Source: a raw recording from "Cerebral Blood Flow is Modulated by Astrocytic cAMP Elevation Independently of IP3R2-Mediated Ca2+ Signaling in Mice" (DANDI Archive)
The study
Astrocytes wrap the brain's blood vessels. The authors ask whether raising astrocyte cAMP changes vessel diameter, and whether this needs calcium release through the IP3 receptor type 2. bPAC, a bacterial enzyme that makes cAMP under blue light, is expressed in mouse cortical astrocytes by AAV. Control and IP3R2-knockout mice, startle and whisker stimulation serve as comparisons.

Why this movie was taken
It is one of many recordings, in bPAC and control mice, of astrocyte calcium around a 25 ms blue-light pulse. This one is a male C57BL/6J bPAC mouse, 10 weeks, under ketamine-xylazine; somatosensory cortex from above, one-photon macroscope. Left: fluorescence of a red astrocytic calcium indicator (brighter when calcium rises; vessels dark; single cells not resolved). Right: smoothed brightness change from the first 14 s (mid-grey none, white brighter, black dimmer; ±22.6%). Blood volume, movement and bleaching also change brightness; neither motion nor bleaching was corrected. The pulse is expected at about 14 s, a time taken from the study's other recordings, not stored in this file. The clip is an excerpt (raw frames 255-704 of 1600, 5 per s, 3 averaged per frame), 0.6 s per frame, 0-89.4 s. Scale not recorded; the view may be rotated or mirrored.

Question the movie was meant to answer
Does the astrocyte calcium signal over the cortex change after the blue-light pulse in a bPAC mouse, and if so when, where and in which direction?

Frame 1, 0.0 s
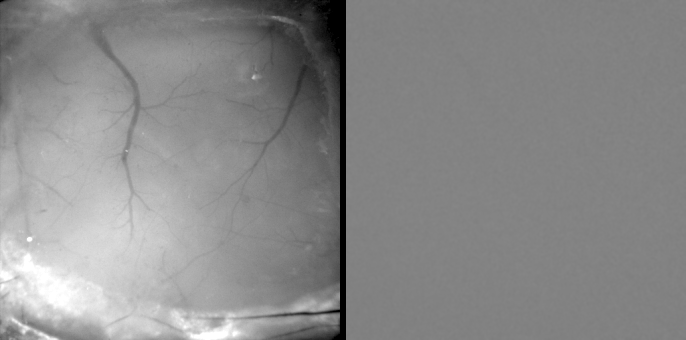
Astrocytes tile this patch of mouse somatosensory cortex, their fine processes among synapses and their endfeet wrapped around the vessels. The red calcium indicator in them gives a pooled glow in which no single cell can be made out. Across it run branching surface vessels, dark because haemoglobin absorbs the light, so a change in blood volume could also shift the signal. Uneven resting brightness probably mixes indicator expression, illumination and tissue depth, and is not a calcium map.

In astrocytes generally, noradrenaline and other transmitters act through Gq-coupled receptors to make IP3, which opens IP3R2 on the endoplasmic reticulum and releases calcium. Other receptors raise cAMP through Gs. Here bPAC should bypass the receptors: blue light makes it produce cAMP inside the astrocytes, and the experiment asks whether calcium then changes too.

For now the cortex is at rest, before the expected pulse at about 14 s. The change map is even, including the enlarged central cortex, with no local calcium event or vessel pattern standing out. Ketamine-xylazine probably helps, since xylazine dampens noradrenaline release, which otherwise drives widespread astrocyte calcium rises. But this frame belongs to its own baseline, so one flat map cannot prove that the astrocytes are silent.

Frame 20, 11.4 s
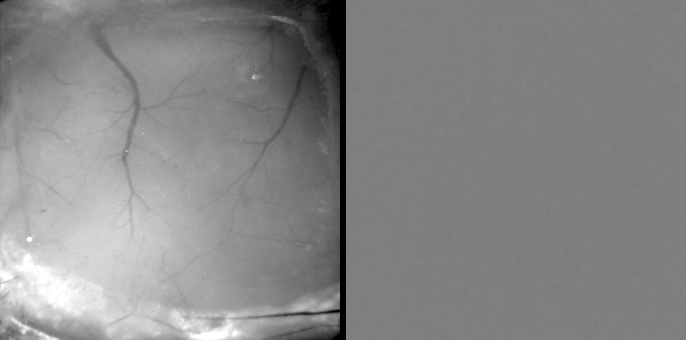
The astrocytes stay at rest through the 11 s leading up to the expected pulse. No part of the cortex brightens or dims on its own, no wave crosses the field, and the vessels keep their course and apparent width without leaving a trace in the change map. A run of flat maps is stronger evidence than the single one at the start: had a large pooled calcium rise come and gone in this time, it should have stood out against the 14 s average. Small events in single cells or endfeet could still be going on, averaged away in this unresolved glow.

At most, the whole field becomes very slightly dimmer, evenly and gradually. Slow bleaching of the indicator is the likeliest reason, though a small fall in resting calcium or a rise in blood volume cannot be excluded. A response to bPAC's cAMP would therefore have to depart from this slow drift in timing, size or pattern.

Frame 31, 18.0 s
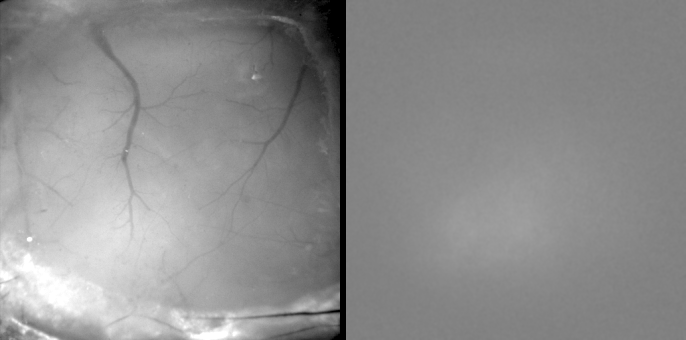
Calcium is probably beginning to rise in a large population of astrocytes. The cortex stays flat through 15.6 s, past the expected pulse. A faint brightening appears at 16.8 s around the terminal branches of the central vessel, and by 18.0 s it is a broad patch a few per cent above baseline, fading outward toward the neighbouring vessel tree. Much of the remaining field is slightly brighter too, reversing the earlier dim drift, so bleaching cannot explain it.

If the pulse came at 14 s, the lag of 2 to 3 s argues against a direct light artefact and would suit cAMP building up before it engages calcium release. In other cells, cAMP can sensitise IP3 receptors through PKA or drive IP3 production through Epac; this movie cannot tell which, if either, acts here. The centre may mark the strongest light or bPAC expression. A fall in blood volume could also brighten the tissue, but the smooth patch does not trace the vessels, whose widths look unchanged.

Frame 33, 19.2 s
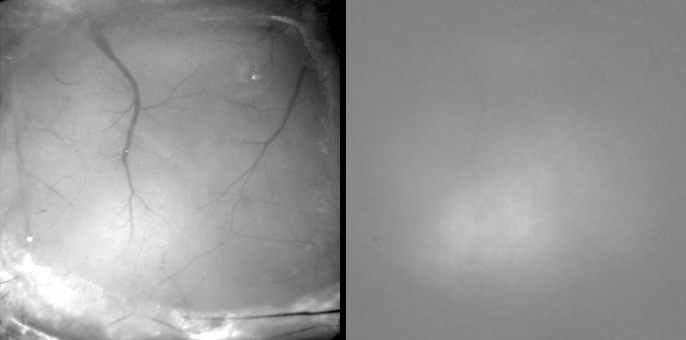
The astrocyte calcium rise is now unmistakable and accelerating. Around the terminal branches of the central vessel, the signal climbs from a few per cent to roughly 10% above baseline in 1.2 s, enough to brighten the raw fluorescence too. The same territory grows stronger in place, while a weaker shoulder extends toward the neighbouring vessel tree. With no travelling front, this looks more like many astrocytes responding nearly together than a wave passed from cell to cell, though rapid spread below this resolution is possible.

Such a steep climb after a slow start would suit calcium-induced calcium release: early release helps open more IP3 receptors, probably IP3R2, once cAMP signalling has raised their drive. That remains a guess here. A fall in blood volume now explains the signal less well, because the surface vessels show no obvious narrowing. A faint darker trace along the central vessel appears in the change map, and could reflect either weaker indicator signal over blood or a slight vascular change.

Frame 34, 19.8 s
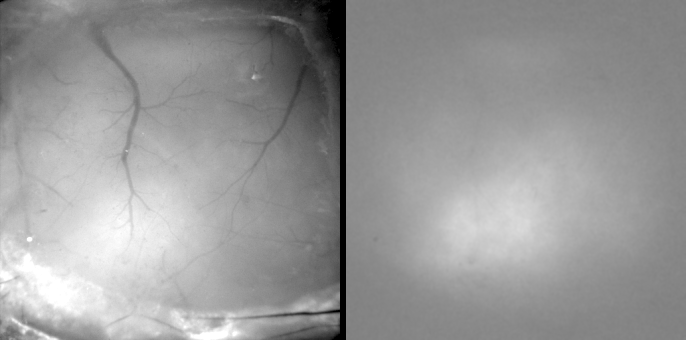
The astrocytes are still releasing calcium faster than they can clear it. Over 0.6 s the signal around the central vessel's terminal branches climbs from roughly 10% to about 15% above baseline, with no plateau yet. SERCA pumps, which return calcium to the endoplasmic reticulum, are probably being outpaced for now.

The response strengthens mainly in place. Its two brightest parts, already faintly separate at 19.2 s, lie either side of the terminal branches. Steady absorption by blood cancels in a relative map, so the gap more likely comes from background light over the vessel that does not respond and dilutes the change. The shoulder toward the neighbouring vessel tree strengthens too, and surrounding cortex lifts by a smaller amount. No travelling front appears, so astrocytes farther out may be responding more weakly or later, perhaps with less light or bPAC; scattered fluorescence from the centre could add to this halo. Gap junctions sharing IP3 or cAMP could help recruit them, but nothing here requires it. The surface vessels keep their apparent width, so a vascular cause remains unlikely.

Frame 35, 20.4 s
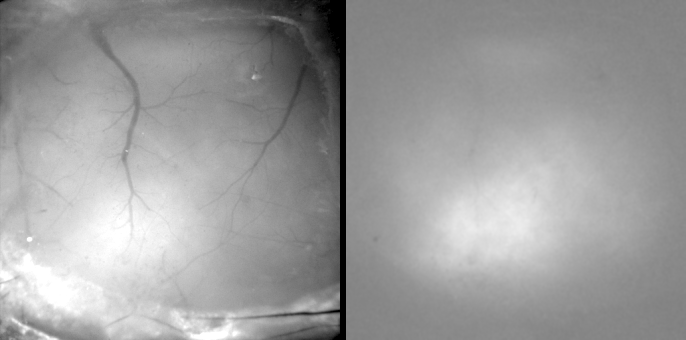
The astrocytes' calcium is still climbing, with release ahead of removal about 6 s after the expected pulse. Around the central vessel's terminal branches the signal goes from about 15% to nearly 20% above baseline in 0.6 s, roughly the pace of the previous step, so the population has not clearly begun to level off. The pooled glow cannot separate higher calcium in each astrocyte from more astrocytes joining; both probably contribute, and the indicator's own binding kinetics smooth the rise.

The two brightest parts are merging into one plateau, and the shoulder toward the neighbouring tree strengthens with them. A faint separate patch also lifts between the upstream trunks of the two vessel trees, with weaker signal between it and the centre. Astrocytes there probably respond to their own light and bPAC, or to a shared drive such as noradrenaline, rather than to a wave from the centre. The surface vessels still show no clear change in width.

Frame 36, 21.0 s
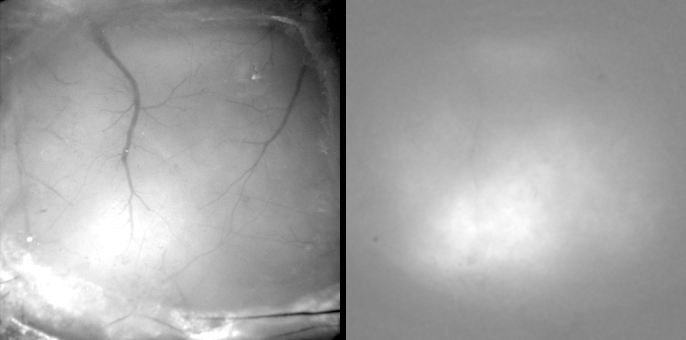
The astrocytes' calcium is still rising, and the response is now gaining at its flanks as well as its core. Around the central vessel's terminal branches the signal passes about 20% above baseline. This step is slightly smaller than the last, so release may be losing its lead as stores empty, high calcium inhibits IP3 receptors and pumps speed up. That is a guess, and the map is close to its upper limit, which could soon hide the true peak.

The shoulder toward the neighbouring vessel tree and the cortex beside the central trunk brighten over much the same outline. The outlying cortex climbs fastest at about 20.3 to 20.5 s, roughly a second after the core. Weaker or later responders could give this lag without a travelling wave, though short-range spread through gap junctions would look similar.

The central vessel's dark trace is clearer, which suits non-responding background light over the vessel, slight movement or a small increase in blood. No change in vessel width is visible.

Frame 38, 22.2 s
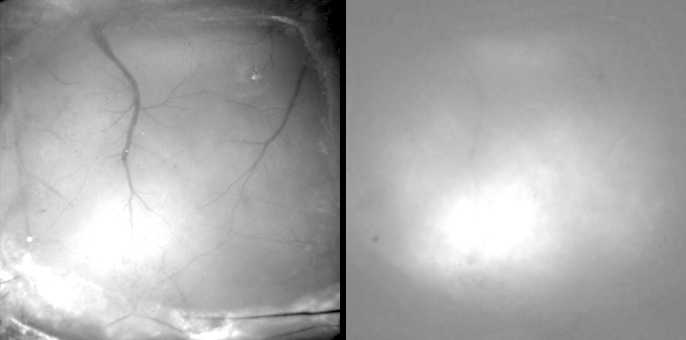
The astrocytes keep releasing calcium faster than they remove it, about 8 s after the expected pulse, but the rise is slowing. At the terminal branches of the central vessel, the signal passes the map's 22.6% limit, first in patches and by 22.2 s as one continuous core. Where the raw fluorescence of the core is not itself saturated, it reaches about 24% above baseline, in steps that shrink from almost 3% to about 1.5% per 0.6 s. The shoulder toward the neighbouring vessel tree slows too, from about 4% to little more than 2% per second, while the cortex on the far side of the central trunk loses less speed. This supports my 21.0 s suggestion that release was losing its lead.

The white core spreads because more tissue crosses the limit, not because a front visibly travels; its surroundings were already raised and climb with it. Probably cAMP signalling outlasts the brief light pulse and sustains release, with IP3R2 a likely route that this mouse alone cannot test. The surface vessels show no clear change in width, so their diameter does not explain the signal, though smaller unresolved vessels could contribute slightly.

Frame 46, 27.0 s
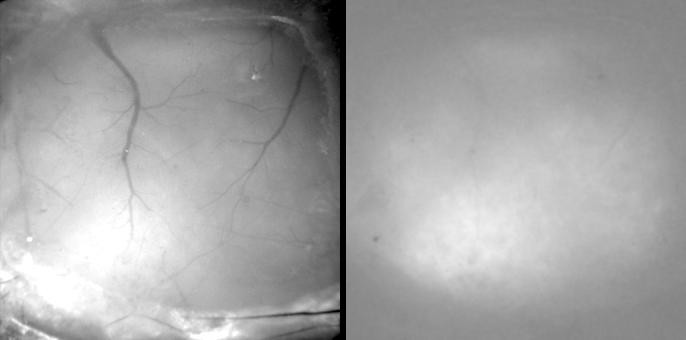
The astrocytes have passed their calcium peak, and removal now outruns release. The clipped core around the central vessel's terminal branches is widest at about 22.8 to 24.0 s, putting the peak roughly 9 to 10 s after the expected pulse. Unsaturated raw fluorescence in its part nearer the neighbouring vessel tree reaches about 25% above baseline. The core then shrinks, and by 26.4 s it is back within range; at 27.0 s it is still close to 20% above baseline.

The tissue does not fall in step. The cortex between the two vessel trees, which rose early, has lost almost 30% of its peak, while that beyond the neighbouring tree and on the far side of the central trunk has lost only about 15%. The brightest part thus shifts to the other side of the terminal branches, and the response flattens without an advancing front. Probably SERCA and plasma-membrane pumps are clearing calcium while stores run down and high calcium closes IP3 receptors, soonest where the response began early and strongly. In neurons, bPAC-driven cAMP signals have a half-decay of about 10 s after a brief flash (PMC8522238), so calcium may be falling before cAMP is gone. Bleaching is too slow to explain this fall; increased blood volume could contribute, but the surface vessels do not visibly widen.

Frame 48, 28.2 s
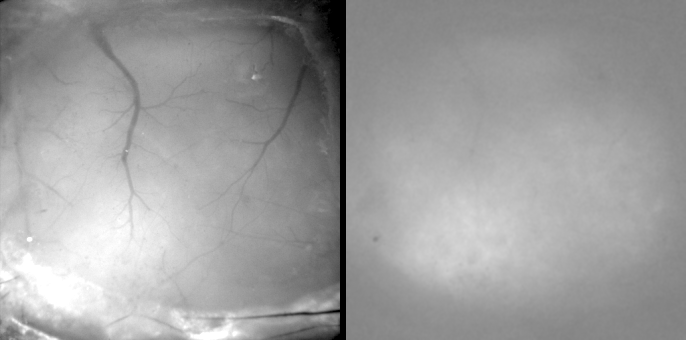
The astrocytes keep clearing calcium across the whole response. Around the central vessel's terminal branches the signal drops from close to 20% to roughly 15% above baseline in 1.2 s, visible in the raw fluorescence too, while the shoulder toward the neighbouring vessel tree slips from about 12% to 9%. Both lose about a quarter of what was left, roughly as expected if pumps remove calcium in proportion to what remains in each cell. The outer flanks, which climbed later, are behind: the shoulder is near half its peak, while cortex beyond the neighbouring tree and on the far side of the central trunk still holds about two thirds.

The fall is about two thirds as fast as the steepest rise, probably because some release continues while SERCA and plasma-membrane pumps work; slow unbinding from the indicator could also stretch it. No front leaves the core, but the order of decline differs across the tissue. The surface vessels do not visibly widen, though more blood in unresolved vessels could deepen the dimming slightly.

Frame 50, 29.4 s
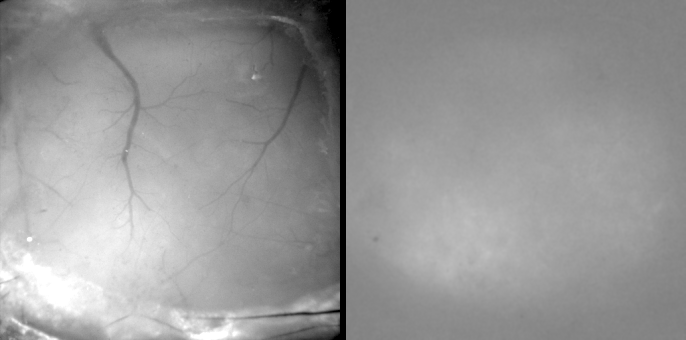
The astrocytes continue to clear calcium, with no sign yet that the decline is slowing much. Around the central vessel's terminal branches, the signal falls from roughly 15% to about 10% above baseline in 1.2 s, much the same step as before. Since less calcium remained to be removed, the fractional loss is larger, perhaps because residual release through IP3 receptors is shutting down while the pumps keep working.

How weakly the cortex responded does not decide how soon it recovers. The shoulder toward the neighbouring vessel tree, at about 6%, and the separate patch between the upstream trunks are both down to about a third of their peaks. Cortex beyond the neighbouring tree and on the far side of the central trunk, also weaker than the core, still keeps about half. The astrocytes between the trees may have started earlier, or may close their release sooner.

The dark trace along the central trunk is fading together with the calcium signal. This supports reading it mainly as non-responding background light over the vessel: an increase in blood that persisted would have kept it dark. The surface vessels still show no visible change in width.

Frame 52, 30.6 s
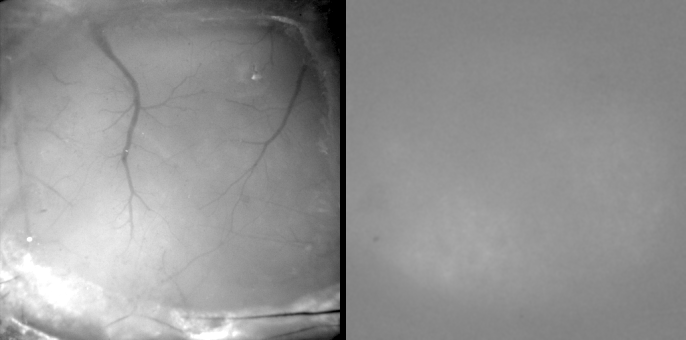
The astrocytes are still clearing calcium, and the population is now nearing its resting level about 16 to 17 s after the expected pulse. Around the central vessel's terminal branches, the signal falls from roughly 10% to about 6% above baseline in 1.2 s, and the shoulder toward the neighbouring vessel tree from about 6% to 4%. The core is now only slightly above its surroundings, and no front leaves it.

A decay driven only by pumps should slow more as it approaches rest, yet the fraction lost per step does not shrink. Probably residual IP3-receptor release is still closing down, or the signal is heading for a level below the 14 s average. An undershoot could come from overactive pumps and drained stores, bleaching, or added blood in unresolved vessels if these dilate. None of this has appeared yet: no area is clearly below baseline, and the surface vessels keep their apparent width.

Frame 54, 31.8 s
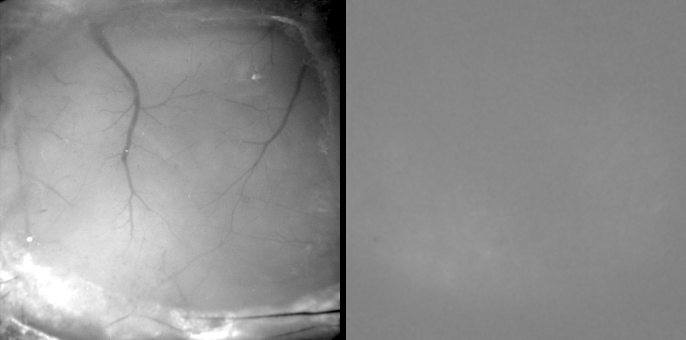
The astrocytes have cleared most of the calcium they released, and the population is close to rest about 18 s after the expected pulse. Beside the central vessel's terminal branches, the signal sinks from roughly 6% to 3 or 4% above baseline in 1.2 s. The shoulder toward the neighbouring vessel tree falls to about 2% and nearly blends into its surroundings. The last faint patch lies at the border of the former core, on the side away from the neighbouring tree, in cortex that responded later than the core and less strongly.

The absolute loss per step is shrinking slightly, as expected when SERCA and plasma-membrane pumps have less calcium left to remove. The fraction lost per step, however, is still growing: almost half of the core's remaining signal goes in this one. A decay settling onto the old baseline should not do this, so the idea from 30.6 s, that the signal is heading below baseline, gains support. No cortex is clearly below baseline yet, and the surface vessels keep their apparent width. Calcium near rest does not mean cAMP is: this indicator cannot show whether bPAC's product still persists.

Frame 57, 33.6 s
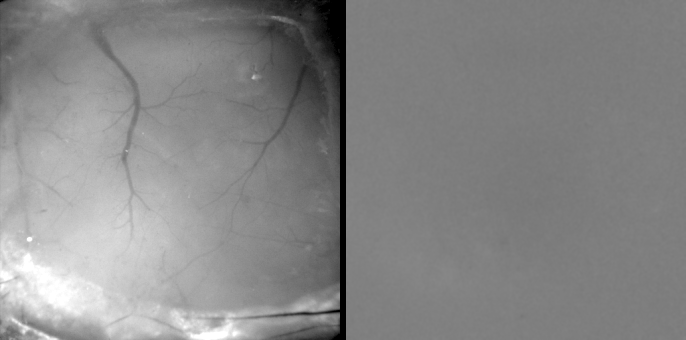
The astrocyte population is back at its resting calcium about 19 to 20 s after the expected pulse, and part of it is slipping below. Beside the central vessel's terminal branches, the last 3 to 4% of the rise fades in place to 1% or less. The cortex between the two vessel trees, including the former shoulder, passes through baseline and becomes faintly darker than its surroundings, by perhaps 1%. It darkens steadily over 1.8 s, so flicker is unlikely, and the undershoot foreshadowed at 30.6 s seems to be starting.

Calcium could fall below rest if pumps stay active while stores are still refilling and release is shut. Added blood in unresolved vessels would also dim the tissue, and bleaching may contribute, though its earlier drift was even and slow. The dip does not trace the surface vessels, and they keep their apparent width, so the movie cannot yet separate these causes.

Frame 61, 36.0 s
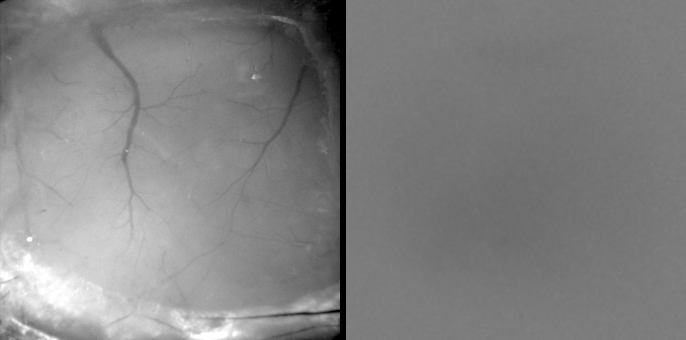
The astrocyte signal now falls below rest across the responding territory, so the undershoot suspected at 33.6 s is real. The cortex between the two vessel trees, already slightly low, dims further, and the last trace of the rise beside the central vessel's terminal branches disappears by about 34.8 s. By 36.0 s, the former core is among the dimmest cortex, roughly 3% below baseline, with weaker dimming around it. The weaker cortex beyond the core, away from the neighbouring tree, crosses baseline last, so the order follows how late each part responded and declined rather than how much calcium it had to clear.

The match with the earlier response links this dip to what came before, and its pace and shape make bleaching alone unlikely. Pumps may still be outworking release while stores refill and IP3 receptors stay closed. Equally, dilation of unresolved vessels would add haemoglobin, which absorbs the light, after the calcium rise. The surface vessels show no clear widening, so both explanations stand.

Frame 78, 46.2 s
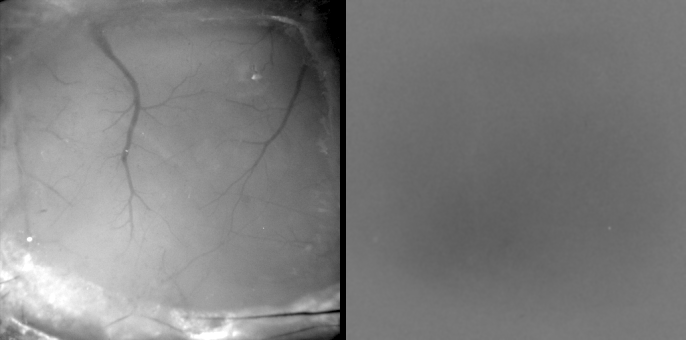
The astrocyte signal sinks further below rest and stays there about 32 s after the expected pulse, so the undershoot already outlasts the calcium rise. Around the central vessel's terminal branches, it deepens from about 3% to 5 or 6% below baseline, mostly by about 42 s and only slightly after that. The weaker dip extends toward the neighbouring vessel tree, over much the same territory that responded, without a moving front.

A faint lighter trace now follows the central trunk, reversing the dark trace seen during the rise. Non-responding background light over the vessel would explain both, and marked widening of the trunk should instead have darkened its edges. The tissue between surface vessels is therefore what dims. Its astrocytes may hold calcium below rest through store refilling and reduced release, or its unresolved vessels may hold more blood, perhaps after cAMP- or calcium-driven dilation. The long, slow course suits either, and bleaching probably adds to the slight dimming of the wider field.

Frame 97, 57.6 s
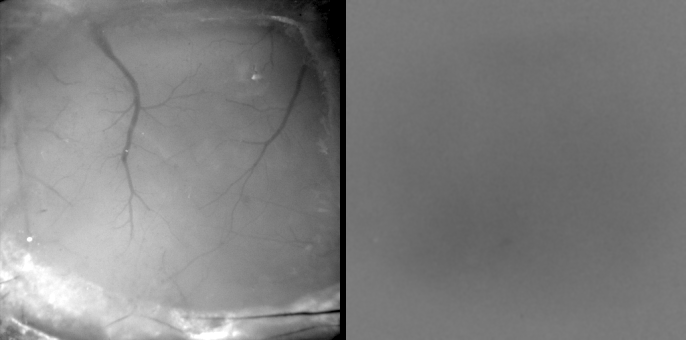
The astrocyte signal stays below rest about 43 s after the expected pulse, but it has stopped sinking. Around the central vessel's terminal branches it holds at about 5% below baseline, and the weaker dip toward the neighbouring vessel tree holds as well, with changes of only 0.1 to 0.3% that are no larger than flicker. The lighter trace along the central trunk is fainter at this moment. Ongoing bleaching would mask part of any recovery, so the flat level could hide a slow return.

A small dark spot beside the terminal branches has become distinct and stays in place. Single-cell calcium would hardly stand out in this pooled glow, so a small vessel holding more blood, perhaps one diving into the cortex, is a possible source; slight movement or a change in focus could also produce it. The spot was already darkening slowly before the expected pulse and has gone on gradually since, so it does not look like a vascular reaction to the pulse. It cannot account for the broad dip, where lowered astrocyte calcium or extra blood in unresolved vessels remain equally possible. The surface vessels keep their apparent width.

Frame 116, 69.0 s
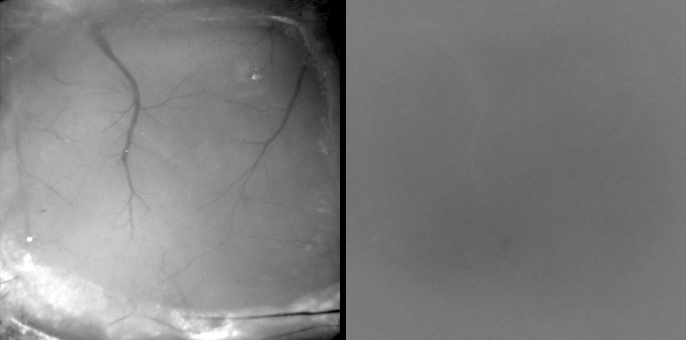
The astrocyte population stays below its pre-pulse signal about 55 s after the expected pulse, with no second calcium rise. Around the central vessel's terminal branches the dip holds near 5%, and the cortex toward the neighbouring vessel tree remains weakly dim. The core now stands out slightly less from the outer side of that tree, by about 1% rather than the 1.4% seen at 46.2 s. This could mean slow recovery in the core masked by bleaching across the field, but the difference is small.

In neurons, cAMP signals driven by a brief flash on bPAC halve in about 10 s (PMC8522238), as the enzyme switches off and phosphodiesterases degrade cAMP. If astrocytes are similar, a dip this long probably reflects something slower downstream, such as incomplete store refilling or extra blood in unresolved vessels, with bleaching added.

The lighter trace along the central trunk is back, so its brief fading at 57.6 s did not signal recovery. The dark spot persists, and the surface vessels show no clear change in width.

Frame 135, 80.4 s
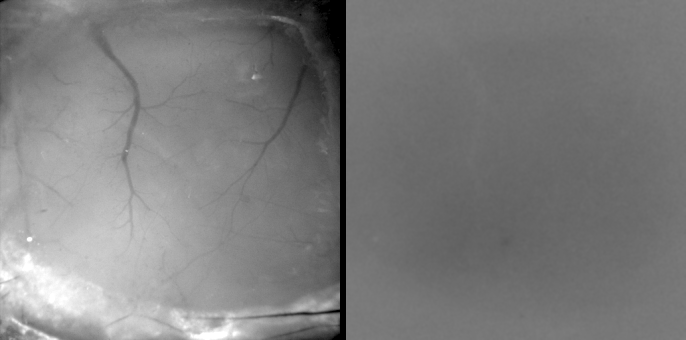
The astrocyte population shows no second calcium rise and no clear return to its pre-pulse signal, about 66 s after the expected pulse. The cortex around the central vessel's terminal branches stays roughly 4 to 5% below baseline, but it now stands out even less from the cortex toward the neighbouring vessel tree, which remains similarly dim. This continues the flattening noted at 69.0 s, although each step is close to flicker.

One reading is that the local part of the undershoot is slowly fading, as stores refill or unresolved vessels lose extra blood, while bleaching keeps the wider field low. Without bleaching correction, the movie cannot show whether astrocyte calcium itself is already back at rest. The small dark spot persists in place and the surface vessels keep their apparent width, so neither adds evidence for what sustains the broad dip.

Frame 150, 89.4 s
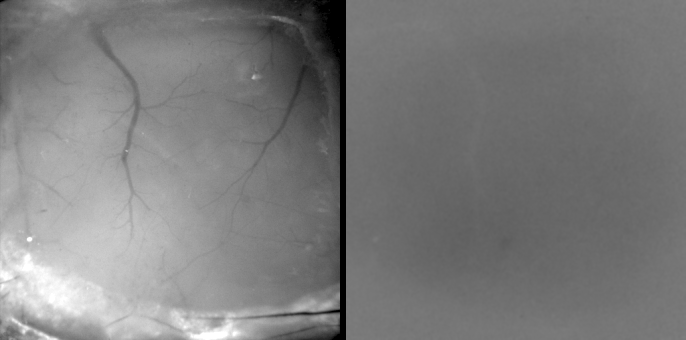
The astrocyte population ends the movie without a second calcium rise and without returning to its pre-pulse signal, about 75 s after the expected pulse. The cortex around the central vessel's terminal branches is still the dimmest, about 5% below baseline, against about 4% toward the neighbouring vessel tree and 2% at the edge of the window. The dip is therefore flatter than at 46.2 s, but not even. The slow dimming before the pulse, about 0.35% per 10 s, would add up to roughly 3% by now if it continued. Bleaching could thus make up over half of the late level, with lowered calcium or extra blood as the remainder; it could not produce the quick fall to 5% by about 42 s. The lighter trace along the central trunk remains, and the surface vessels keep their apparent width.

Over the whole movie, astrocyte calcium most likely rose from about 17 s, earliest around the terminal branches, peaked near 23 to 24 s, and was back at rest by about 34 s, before the long undershoot. The delay and territory suit a bPAC-cAMP response, but one recording without a stored pulse time or its own control cannot prove that cause, nor show whether IP3R2 carried the release.

